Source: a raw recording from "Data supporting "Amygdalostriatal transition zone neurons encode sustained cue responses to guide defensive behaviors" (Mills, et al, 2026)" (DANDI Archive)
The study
The authors image Drd1a- or Drd2-expressing neurons of the amygdalostriatal transition zone (ASt), between the amygdala and the tail of the striatum, in freely moving mice, to ask how they represent threat and reward cues and how this relates to defensive behaviour. Controls had unpaired tones and outcomes; another task was contextual fear conditioning.

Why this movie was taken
It is one of many routine recordings, imaged trial 8 of 30, from male Drd2-Cre mouse J588, trained on one reward-paired and one shock-paired tone. One-photon head-mounted imaging of an unnamed calcium indicator, brighter when a neuron is active. Left: fluorescence, mostly out-of-focus glow. Right: local change from each pixel's 30th-percentile baseline, smoothed in space and over 3 frames, diffuse background subtracted; active cells are bright spots, paired light and dark edges residual motion. 159 frames over 21.06 s, each averaging 2 raw frames; authors' motion correction; scale not recorded. Shock-predicting tone from 8.8 s, nominally 10 s; shock or reward delivery not logged. Mouse in reward port 0.0-4.5 and 6.4-7.8 s; fastest body movement about 10.5-12.6 s. Not chosen for its content; may be uneventful.

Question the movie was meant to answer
Does the activity of Drd2-expressing ASt neurons change around the shock-predicting tone, and if so where, when and for how long?

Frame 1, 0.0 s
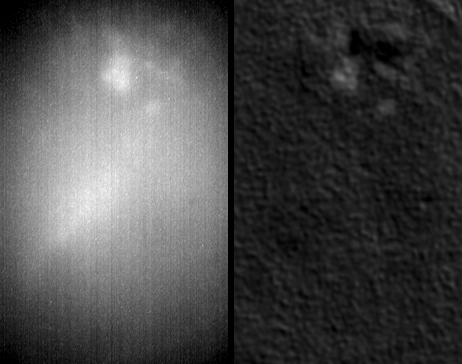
The cells here are Drd2-expressing neurons of the amygdalostriatal transition zone. By analogy with the rest of the striatum, most are probably GABAergic spiny projection neurons, which sit silent at a hyperpolarised resting potential (about -80 mV in neighbouring caudal striatum, PMC8854186) until convergent excitatory input drives them to fire. That input here probably includes auditory and multimodal thalamus, which projects to this zone (PMC11082296), with sensory cortex and amygdala. Their D2 receptors couple to Gi, so dopamine generally dampens their excitability. Spikes open voltage-gated calcium channels, and the indicator brightens, then fades over a longer time than the spikes themselves take. The experiment asks whether a learned shock-predicting tone, still 8.8 s away, recruits these cells.

Now the mouse is in the reward port, and the population is mostly near baseline, with only a few sources raised. A clustered source, possibly more than one neuron, and a smaller, rounder, probably single cell nearby both exceed their local baselines, so some activity exists before any threat cue. The strong glow across the rest of the tissue has no matching local change and is mainly out-of-focus fluorescence. Two cell-sized dark patches beside the cluster may be neurons dimmer than their own baseline, or tissue slightly displaced from its usual place. Being below that baseline only means less calcium than at other times in the clip, and is not evidence of inhibition.

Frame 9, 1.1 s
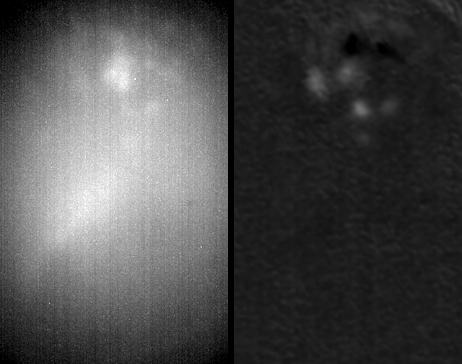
At least two, probably three, further Drd2 neurons become active while the mouse is still in the reward port, more than 7 s before the tone. A compact cell next to the small round one starts to brighten at about 0.5 s and peaks by 0.8-0.9 s, with a weaker, separate source just beyond it rising alongside and fading within a second. A broader source on the far side of the cluster follows, faint at 0.9 s and clear at 1.1 s. Such rises over a few hundred milliseconds fit calcium entry during short spike bursts. The stagger suggests separate cells reaching threshold at different times, perhaps under shared excitatory drive.

All three rise in place in the raw fluorescence too, and the tissue moves very little meanwhile, so motion is an unlikely cause; the broad source could still hide more than one cell. The original cluster and round cell stay raised but sink slowly. This reward-port or spontaneous activity is a baseline that any tone response must exceed.

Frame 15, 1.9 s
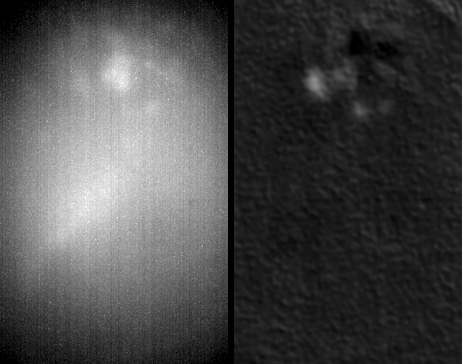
Activity shifts within the local group: the broad source beyond the cluster keeps gaining calcium while the earlier sources decline. It strengthens mostly by 1.3 s, then stays high and edges up again by 1.9 s. Renewed spiking probably sustains it, although slow indicator decay could hold the signal up without continued firing. Its breadth could still hide more than one cell.

The compact cell has dimmed to little over half its peak but remains above baseline, the round cell weakens, and the faint source beyond them nearly disappears. These falls fit calcium clearance after firing slows, with no need for active inhibition. The cluster also declines slowly and smoothly. Coarser texture appears across the field by 1.5 s as the brain moves relative to the sensor, but once that is corrected the tissue itself is displaced by only a fraction of a pixel, so motion need explain little of these losses. The mouse is still in the port, so these differing time courses are pre-tone activity.

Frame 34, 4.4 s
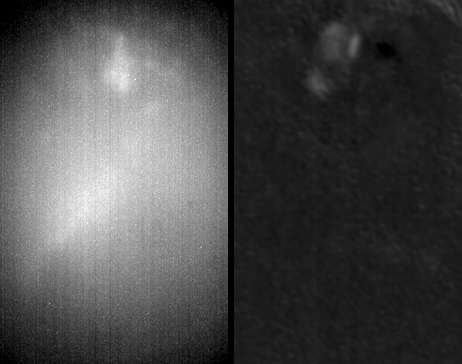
A Drd2 neuron fires a strong burst in the reward port, nearly 7 s before the tone. Just above the cluster, where a dark patch had been, a narrow, elongated cell lights up between 1.9 and 2.4 s and briefly becomes the brightest source, with the same rise in raw fluorescence. The tissue shifts by only about half a pixel, so spike-driven calcium entry is far likelier than displacement, and the dark patch was probably this cell in its quiet state. A small source far from the group rises at the same moment and is mostly gone by 3.2 s, as a brief burst would be; the coincidence may mean shared drive or chance.

Calcium from the earlier activity winds down. The compact and round cells sink to near baseline by about 3.6 s, while the broad source stays strong until about 3.0 s, then fades gradually without vanishing. The original cluster declines smoothly throughout, as expected of calcium clearance after firing slows. The newly active cell has lost more than half its signal by 4.4 s.

A broad, rounded source beside it emerges faintly at 4.0 s and is clear by 4.4 s. It keeps growing after the tissue settles, so real calcium entry is likely, perhaps in a neuron out of focus, though the small shift as it appears leaves some doubt. The tone is still over 4 s away.

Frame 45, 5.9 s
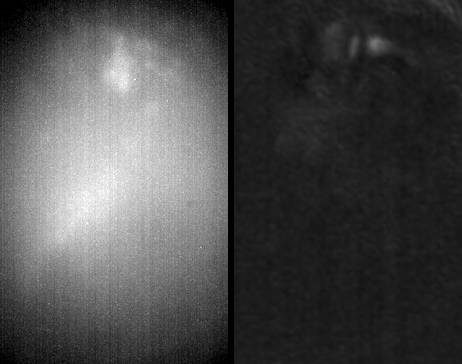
A Drd2 neuron probably fires a fresh burst about 3 s before the tone, after more than a second in which calcium elsewhere mostly drains. Between 5.6 and 5.9 s a compact source lights up beyond the narrow cell that burst at 2 s, where a dark patch had persisted, and the raw fluorescence brightens there too. A rise this fast fits spike-driven calcium entry. The tissue moves by only a fraction of a pixel, so displacement is an unlikely cause, and the dark patch was probably this cell below its own baseline, which would not by itself show inhibition. The mouse is between port visits, so neither sound nor reward-port occupancy explains the burst.

The broad source fades almost to baseline, and the rounded source and the narrow cell dim more slowly, as expected if firing has slowed or stopped and calcium is being cleared. A faint, diffuse brightening below the broad source at 5.9 s is present in the raw fluorescence as well; it could be deeper cells or neuropil, or a focus change.

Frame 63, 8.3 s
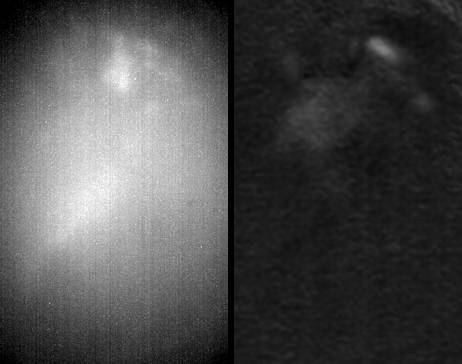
The bright Drd2 source probably fires a second burst during the second port visit. It first rises further to about 6.3 s, before port entry, loses nearly half its signal by 7.2 s, then regains its full height between 7.3 and 7.9 s. A rise that large cannot come from slow indicator decay, so firing must have paused or slowed and then resumed. The signal also lengthens obliquely, so a neighbouring cell may have joined. The rounded source and the narrow cell beside it fade to near baseline by 8.3 s.

The diffuse patch stays weak but steady until 7.9 s, including while the texture is calm, which makes a brief focus flicker less likely. It then strengthens and spreads by 8.3 s as a small, probably single-cell source appears apart from it. This may be shared input to deeper cells and neuropil just after the mouse leaves the port at 7.8 s, although a focus change cannot be excluded for the diffuse part. Both changes precede the tone by about half a second, so it cannot have evoked them.

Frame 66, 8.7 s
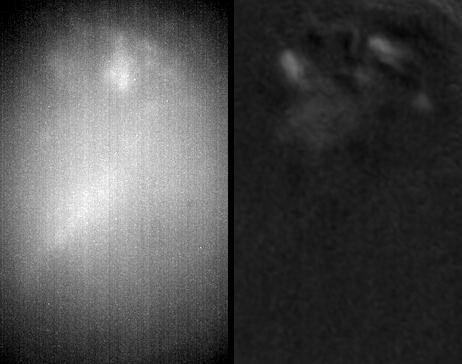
Another Drd2 neuron probably begins firing just before the tone, while activity in the diffuse patch subsides. An elongated source at the side of the group opposite the bright one is barely visible at 8.3 s and climbs at each step to become one of the strongest signals by 8.7 s. The raw fluorescence also brightens there. This steady climb fits calcium building up over several spikes, though one-photon blur could merge two neighbouring cells. Because the rise is under way by 8.4 s, the tone at 8.8 s cannot have started it, even allowing for the three-frame smoothing; any later increase here must be judged against this rise.

The bright source weakens by nearly a third in both raw fluorescence and local change, so its firing has probably eased and calcium is clearing. The streaks and dark edges that sharpen around it suggest that slight movement adds to the change, and may explain the weak patch beneath it. The diffuse patch fades over about 0.4 s, suggesting a brief rise in deeper cells or neuropil, or a passing focus change. The small separate source holds.

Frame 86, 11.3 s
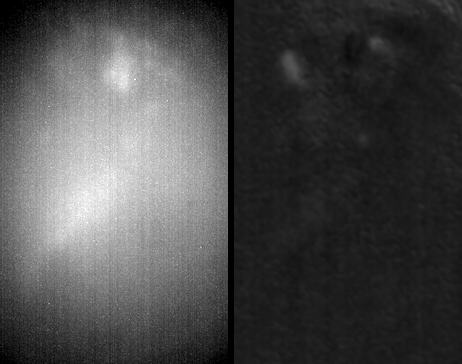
Two Drd2 neurons change early in the shock-predicting tone, each modestly. The elongated source, which had levelled off at 8.7-8.9 s, steps up again by about a third at 9.1-9.2 s, 0.1-0.4 s after tone onset, then declines slowly. A compact, round source starts at about 9.5-9.6 s, 0.7-0.8 s after onset, peaks near 9.9 s and is almost gone by 11.3 s, a quick rise and a fall of about one second that fit a short burst followed by clearance. Both steps come in calm tissue and before the fastest body movement, so motion is an unlikely cause. Auditory drive is plausible, and neurons of the neighbouring auditory striatum do respond to conditioned tones (PMC10636191). But the elongated cell was already firing before the tone, and the round source lies where a weak source rose at 0.9 s in the reward port, so coincidence is also possible.

Few other cells are recruited. The bright source, the diffuse patch and the small separate source fade, consistent with reduced firing and no need for inhibition. A faint band over the strongest background glow from about 10.3 s could be neuropil activity, but defocus is likelier as movement begins, and sharp paired edges at 10.9 s mark motion.

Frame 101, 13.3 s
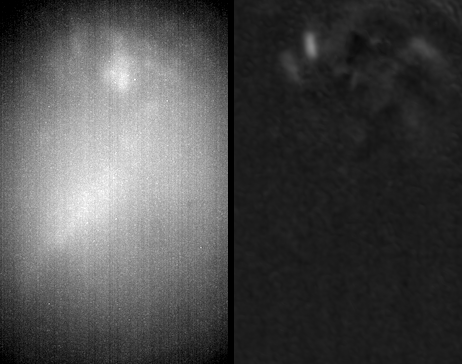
Several Drd2 neurons probably begin firing almost together about 4.4 s into the tone, the most coordinated rise since it began. Between 13.1 and 13.3 s a compact source beside the elongated one goes from near baseline to the brightest in the field, and the raw fluorescence brightens there too. A broader oblique source appears beyond the old bright one, with weak diffuse patches below. The raw glow of that side of the tissue also starts to rise from 13.1 s, so deeper cells or neuropil may be joining. The rise comes about half a second to a second after the mouse, having moved fast, becomes almost still. Tissue texture is calm, so motion is unlikely for the compact source; a focus change could contribute to the diffuse parts. Shared excitatory input is plausible, but the delay argues against a simple tone-onset response. Sustained threat processing, the change from movement to stillness (perhaps freezing) or coincidence all remain possible.

Before this, calcium only drains: the small round and bright sources fade and the elongated one declines slowly. The sharp paired edges near 12.0 s are brain motion during fast movement.

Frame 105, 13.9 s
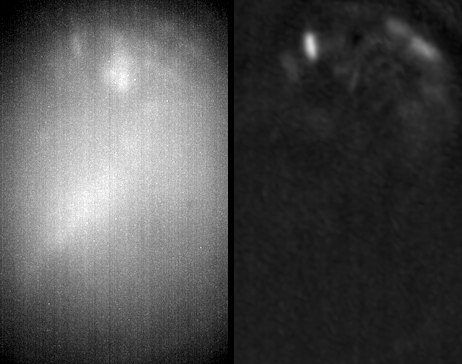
The coordinated rise builds and draws in more Drd2 neurons about 5 s into the shock-predicting tone, and it is wider than the bright cells alone. The compact source brightens at every step to 13.9 s, with a matching rise in raw fluorescence. The oblique source climbs alongside it, so both cells are probably still firing and adding calcium faster than it is cleared. A neighbour beyond the oblique source appears faintly at 13.7 s and is clear by 13.9 s, and a weaker, diffuse patch on its other side emerges last. Around them the raw glow of this whole corner of the tissue has risen by about 7% since 13.1 s, a change that the local measure subtracts away. Many out-of-focus Drd2 cells or their neuropil are therefore probably active too, with a smaller contribution possible from scattered light or focus.

This spread, well after the fastest movement and in calm tissue, fits growing excitatory drive to a local part of the population, perhaps with cells differing in how readily they reach threshold. The elongated source keeps fading beside the brightening compact cell, so recruitment remains selective. The late onset suggests processing during the tone or a changed behavioural state, but one trial cannot separate these from coincidence.

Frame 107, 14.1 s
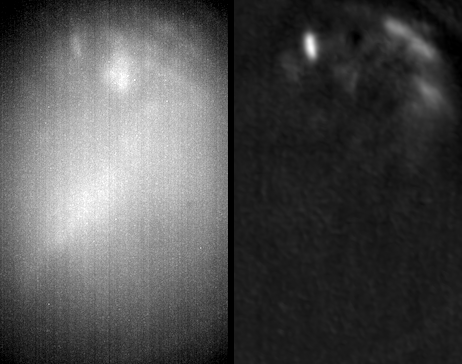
Activity in the local group spreads along the edge of the imaged tissue about 5.2 s into the tone, while the compact cell and the oblique source near their plateau. The weak patch next to the oblique source sharpens at each step into a distinct elongated source with a diffuse halo. That concentrated core makes a Drd2 neuron likelier than neuropil alone, and the halo belongs to the broad rise in glow, which also keeps growing, so deeper cells or neuropil are probably active around it.

The neighbour on the oblique source's other side also brightens. The oblique source stops rising and blends with it, suggesting that its firing has eased while its neighbours gain calcium. The compact cell is still gaining slightly, so its spiking probably continues.

Some caution is needed: the tissue moves by about a quarter of a pixel and the dark margin deepens, so a small movement or focus change at this edge could exaggerate the spread. The shift is too small to create the new source.

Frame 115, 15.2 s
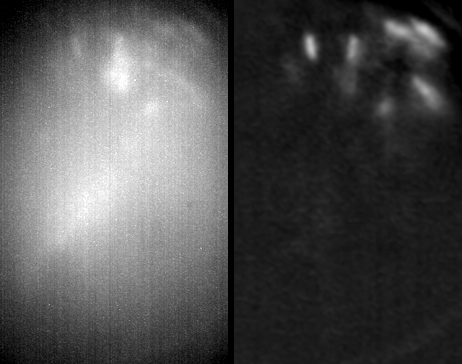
A second wave of Drd2 neurons probably starts firing about 6.2 s into the tone, as the compact cell that led the first wave fades. From about 15.0 s an elongated cell lights up just above the site of the original cluster, and a weaker patch brightens on the cluster's site. A small round source appears apart from it almost simultaneously. The elongated cell is the one that burst in the reward port at 2 s, and the round source sits where the round cell was raised at the start, so these are neurons also active outside the tone. Raw fluorescence brightens at both sites while the compact cell holds its position, so spike-driven calcium entry is likelier than motion. The glow of this part of the tissue steps up again at the same time, consistent with a wider local population receiving input.

Along the tissue edge, another source emerges from about 14.3 s and becomes strong by 15.2 s, while the lower elongated source rises to about 14.5 s and then holds. This persistence weakens the motion concern there. The staggered, overlapping activity fits shared drive recruiting different cells over time, but tone processing and changing behaviour remain inseparable here.

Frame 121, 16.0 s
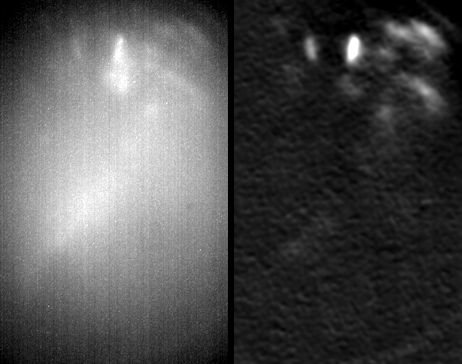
One Drd2 neuron now dominates the second wave, while most of the other active cells lose calcium. The elongated cell that lit up at about 15.0 s climbs steeply to become the brightest in the field by 15.6 s. The display clips from then on, but its raw fluorescence is still climbing at 16.0 s, about 7 s into the tone, so calcium entry still exceeds clearance and a strong, continuing spike burst is likely. Its peak is already well above that of its own burst in the reward port.

The compact first-wave cell keeps dimming, as expected if firing has eased and calcium is clearing. The small round source and edge group also weaken, so this is not a uniform rise in drive. The patch at the bright cell's end fades too, so it is probably a separate source rather than that cell's scattered light.

From 15.6 s coarser texture shows that the brain has moved by a couple of pixels relative to the sensor. Most of this is corrected, but the remainder may contribute to a faint patch filling the dark gap between the edge sources and to the weak band over the strongest glow.

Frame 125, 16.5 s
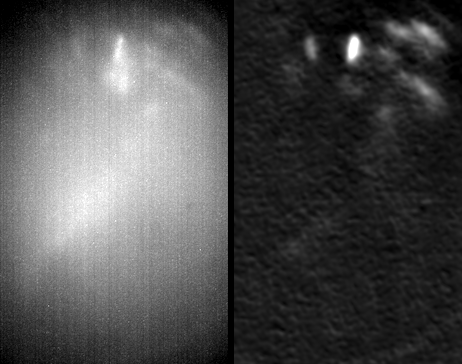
No further Drd2 neurons clearly join during this half second, about 7.2 to 7.7 s into the tone, and the second wave narrows to one strongly active cell. The dominant elongated cell reaches its highest raw fluorescence at about 16.1-16.4 s and only just begins to fall by 16.5 s. For that short plateau, continued spiking probably balances calcium clearance, and then firing starts to ease.

Elsewhere, calcium drains gradually: the compact first-wave cell, the small round source and the patch at the dominant cell's end all dim, and the edge group weakens while remaining raised. The diffuse glow of this part of the tissue falls as well. The sources fade in place and at different rates, which fits firing that has eased in each cell more than movement or a general loss of focus. The dominant cell's persistence beside them also argues against bleaching. The tone should still be on, so its continued presence alone does not keep the whole group firing.

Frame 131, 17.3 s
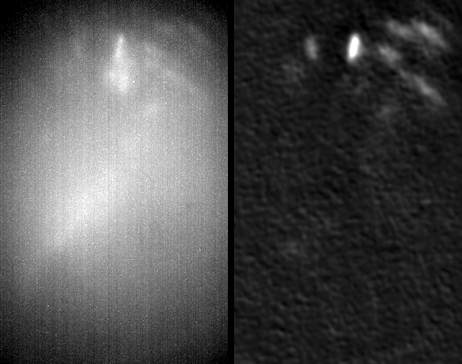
A weakly active Drd2 source in the gap between the dominant cell and the edge group regains calcium about 8 s into the tone, while most of its neighbours drain. It was faintly raised at 16.0-16.3 s, dips by 16.7 s, then brightens again to become distinct by 17.1-17.3 s. The second rise comes while the tissue barely moves, so it probably reflects renewed spiking, whereas brain movement may have contributed to the first. It lies where the bright pre-tone source had extended obliquely at about 8 s, so the same cell, or its close neighbour, may be firing again. Neuropil or a slightly deeper cell could contribute.

The dominant cell remains the brightest, but its raw fluorescence has fallen by roughly a sixth since its peak, so its firing has eased. The lower edge source loses its halo and slims to a core, and the small round source and the patch at the dominant cell's end fade toward baseline. Late-tone activity therefore passes between individual cells at different times; with shock delivery unlogged, its trigger remains unknown.

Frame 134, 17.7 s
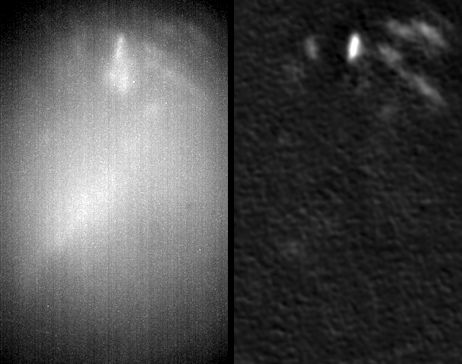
No new Drd2 neurons clearly join about 8.5-8.9 s into the tone, and the local group slowly loses calcium. The source in the gap stops gaining signal and begins to fall, so its late burst was probably weak or brief, with clearance now exceeding calcium entry. The compact first-wave cell dims a little further, continuing the slow drain that began around 14.5 s, and the small round source is close to baseline.

The dominant cell keeps its place and stays by far the brightest, but its raw fluorescence falls by about a tenth over this interval, continuing the decline that began at 16.5 s. Residual firing may slow that fall, since the round cell of the early tone lost its signal within about a second. The edge sources also remain raised. The tissue moves by less than a pixel, so these differences belong to the cells more than to motion. Activity still outlasts the first wave in a few cells, with no sharp change in them before the tone's nominal end at 18.8 s.

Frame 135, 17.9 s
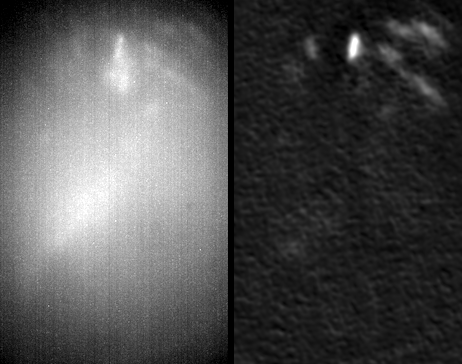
The resolved Drd2 neurons barely change over these 0.2 s, about 9 s into the shock-predicting tone, but the diffuse glow of the whole tissue steps up. Raw fluorescence rises by about 3% within one or two frames, most strongly over the background glow and across the field below the active group, while the active cells do not share the jump. A sudden rise in neuropil or many out-of-focus Drd2 cells would look like this, perhaps from a brief common input. However, a focus or illumination change, or blood flow, could also produce so uniform a step, and a similar one came at 10.3 s as fast movement began. This time the mouse is moving slowly and shock delivery is unlogged, so its trigger is unknown.

Among the cells, no new neuron clearly joins and none abruptly stops. The dominant cell stays very bright in the same place. The edge group and the source in the gap hold their modest levels, while the compact first-wave cell and the small round source dim at most slightly, in line with continued calcium clearance. The resolved late-tone pattern therefore remains confined to a few cells, still about 0.9 s before the tone's nominal end.

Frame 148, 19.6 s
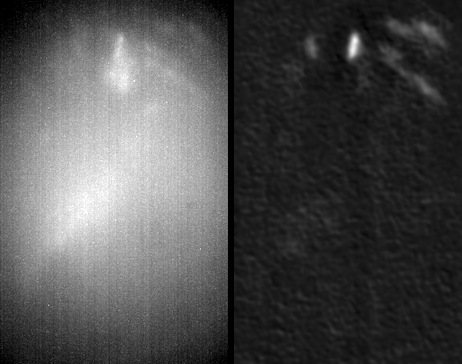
Most Drd2 neurons pass the tone's nominal end at 18.8 s without an abrupt change, but the compact first-wave cell begins to brighten again about 0.7 s later. Between 19.3 and 19.6 s its signal rises by about half, in raw fluorescence too and in the same place, while its neighbours keep falling. That fits a fresh small burst rather than motion or leftover calcium. Tone offset, an unlogged outcome, behaviour or coincidence could each explain it.

The dominant cell keeps its place, but its raw fluorescence continues the steady decline that began at about 16.5 s, with no step at tone offset. Its firing has eased; slow clearance or some residual spiking carries the signal past the tone. The same cell also faded slowly after its burst in the reward port, so part of this may be its own calcium handling.

The source in the gap fades most, as expected after a weak or brief burst, and the edge sources dim only modestly. The weak patch below the lower edge source sinks into the background, and the diffuse glow that stepped up at 17.9 s drains slowly. Tissue texture stays calm. No population-wide burst marks an outcome, but with shock delivery unlogged, that cannot show how these cells respond to shock.

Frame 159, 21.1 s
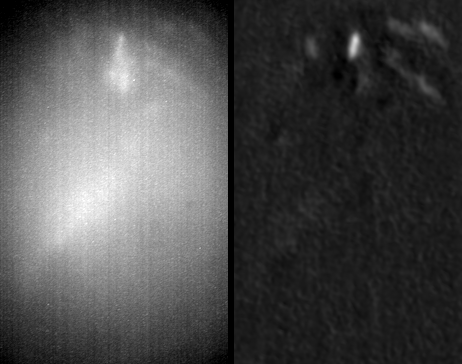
The compact first-wave Drd2 neuron completes a second, smaller burst after the tone's nominal end, while the other active cells continue to lose calcium. Its signal peaks at about 19.8 s, roughly double its level at 19.3 s, then decays over about two seconds and is still slightly raised when the recording stops. No new cell joins.

The dominant cell's core gets smaller and dimmer in place but stays the strongest source. It takes about 7 s to fall by two-thirds, far longer than the second or so of the round early-tone cell, so residual firing is plausible, although this cell also faded slowly after its reward-port burst. The gap source nearly disappears, and the edge sources slim and fade more slowly.

Two dark spots on the site of the original cluster deepen from about 20 s. They could be cells sinking below their own baselines, but by 21.1 s the tissue texture has changed and another dark spot appears, so a small movement or focus shift probably contributes. Inhibition cannot be inferred.

In this trial, the main activity is a staggered sequence in a few neighbouring cells, with a broad rise in glow around them, starting about 4.4 s into the tone. At least one of those cells, the dominant one, had also fired strongly before it. Pre-tone activity, movement and unlogged shock leave its cause open.

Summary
Drd2-expressing ASt neurons are probably mostly inhibitory spiny projection neurons. In related striatum, such cells stay quiet until convergent excitatory input drives spikes; calcium then enters and clears more slowly than the spikes. Here activity was sparse and passed between cells. Before the tone, sources near one another rose at different times (0.5-1.1 s), a narrow elongated cell burst at 2.0-2.4 s in the reward port, another brightened at 5.6-5.9 s and again at 7.3-7.9 s, a diffuse patch strengthened by 8.3 s, and an elongated source climbed from 8.3 s. After tone onset at 8.8 s, that source stepped up again at 9.1-9.2 s, and one round source rose from 9.5 s, peaked near 9.9 s and faded by 11.3 s. Fast movement followed with little clear recruitment. From 13.1 s, soon after the mouse became almost still, a compact cell and an edge group rose while the surrounding glow climbed broadly. From about 15.0 s a second wave included the narrow cell that had burst at 2 s, now dominant and at its peak near 16.1-16.4 s. Diffuse glow stepped up across the field at 17.9 s. Most signals then drained, but the compact cell rose again at 19.5-19.8 s, and the dominant cell remained raised at 21.1 s, past the nominal tone end at 18.8 s.

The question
Partly. Activity does change during the tone, clearly in a few cells and, less certainly, in out-of-focus cells or neuropil around them. Early changes are small: one source already rising before the tone steps up 0.1-0.4 s after onset, and one round source rises 0.7-0.8 s after it and is almost gone by 11.3 s. The main change starts about 4.4 s into the tone: the compact cell and edge group by 13.9 s, with a rise in raw glow of about 10% or more in that corner by 15.2 s, then the dominant cell from about 15.0 s, still raised at 21.1 s. These sources lie near one another and along one edge of the imaged tissue. The dominant cell had already fired strongly at 2.0-2.4 s, and the round early-tone source lies where a weaker rise occurred at 0.9 s, so neither is active only in the tone. Single trials from other mice point the same way: in another trained mouse a group lit up within about a second of the tone, alongside fast movement, a second trained mouse showed little at onset, and cells also took turns in two unpaired controls. The tone's role is therefore unproven; one trial, movement and unlogged shock prevent a causal answer.

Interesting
1. Neighbouring cells rise in sequence (13.1-15.2 s) just after the mouse stops moving. This could reflect shared drive meeting different thresholds, a shift to stillness or freezing, or chance. The stagger is fairly certain, its cause is not. In other striatum, small subsets of such neurons are engaged moment by moment, and shared background can create false correlations (PMC11057506). Test whether the order repeats across trials and follows tone time or movement, with shuffled controls.

2. The dominant cell fires both in the reward port (2.0-2.4 s) and late in the tone (from about 15.0 s), about twice as strongly the second time. It could respond to reward context as well as threat, or fire unrelated to either. Its late signal falls with a time constant of about 7 s, against about 1 s for the round early-tone cell, which suggests continued firing; but it also faded slowly after its first burst, so cell-specific calcium handling remains possible. Test by aligning its events to ports and tones over all trials, with electrical recording of tagged Drd2 cells.

3. The compact cell fires again 0.7 s after the nominal tone end (19.5-19.8 s). The rise is fairly certain, its cause is not: offset, an unlogged outcome, behaviour or coincidence. Test by aligning trials to tone offset with logged shocks.

4. Diffuse glow changes at 8.3, 13.1-15.2 and 17.9 s, perhaps input to deeper cells or neuropil. Confidence is moderate for the second, which is confined to one corner, and low for the nearly uniform step at 17.9 s, where focus, illumination or blood flow could act. Compare a calcium-independent signal and use two-photon imaging.

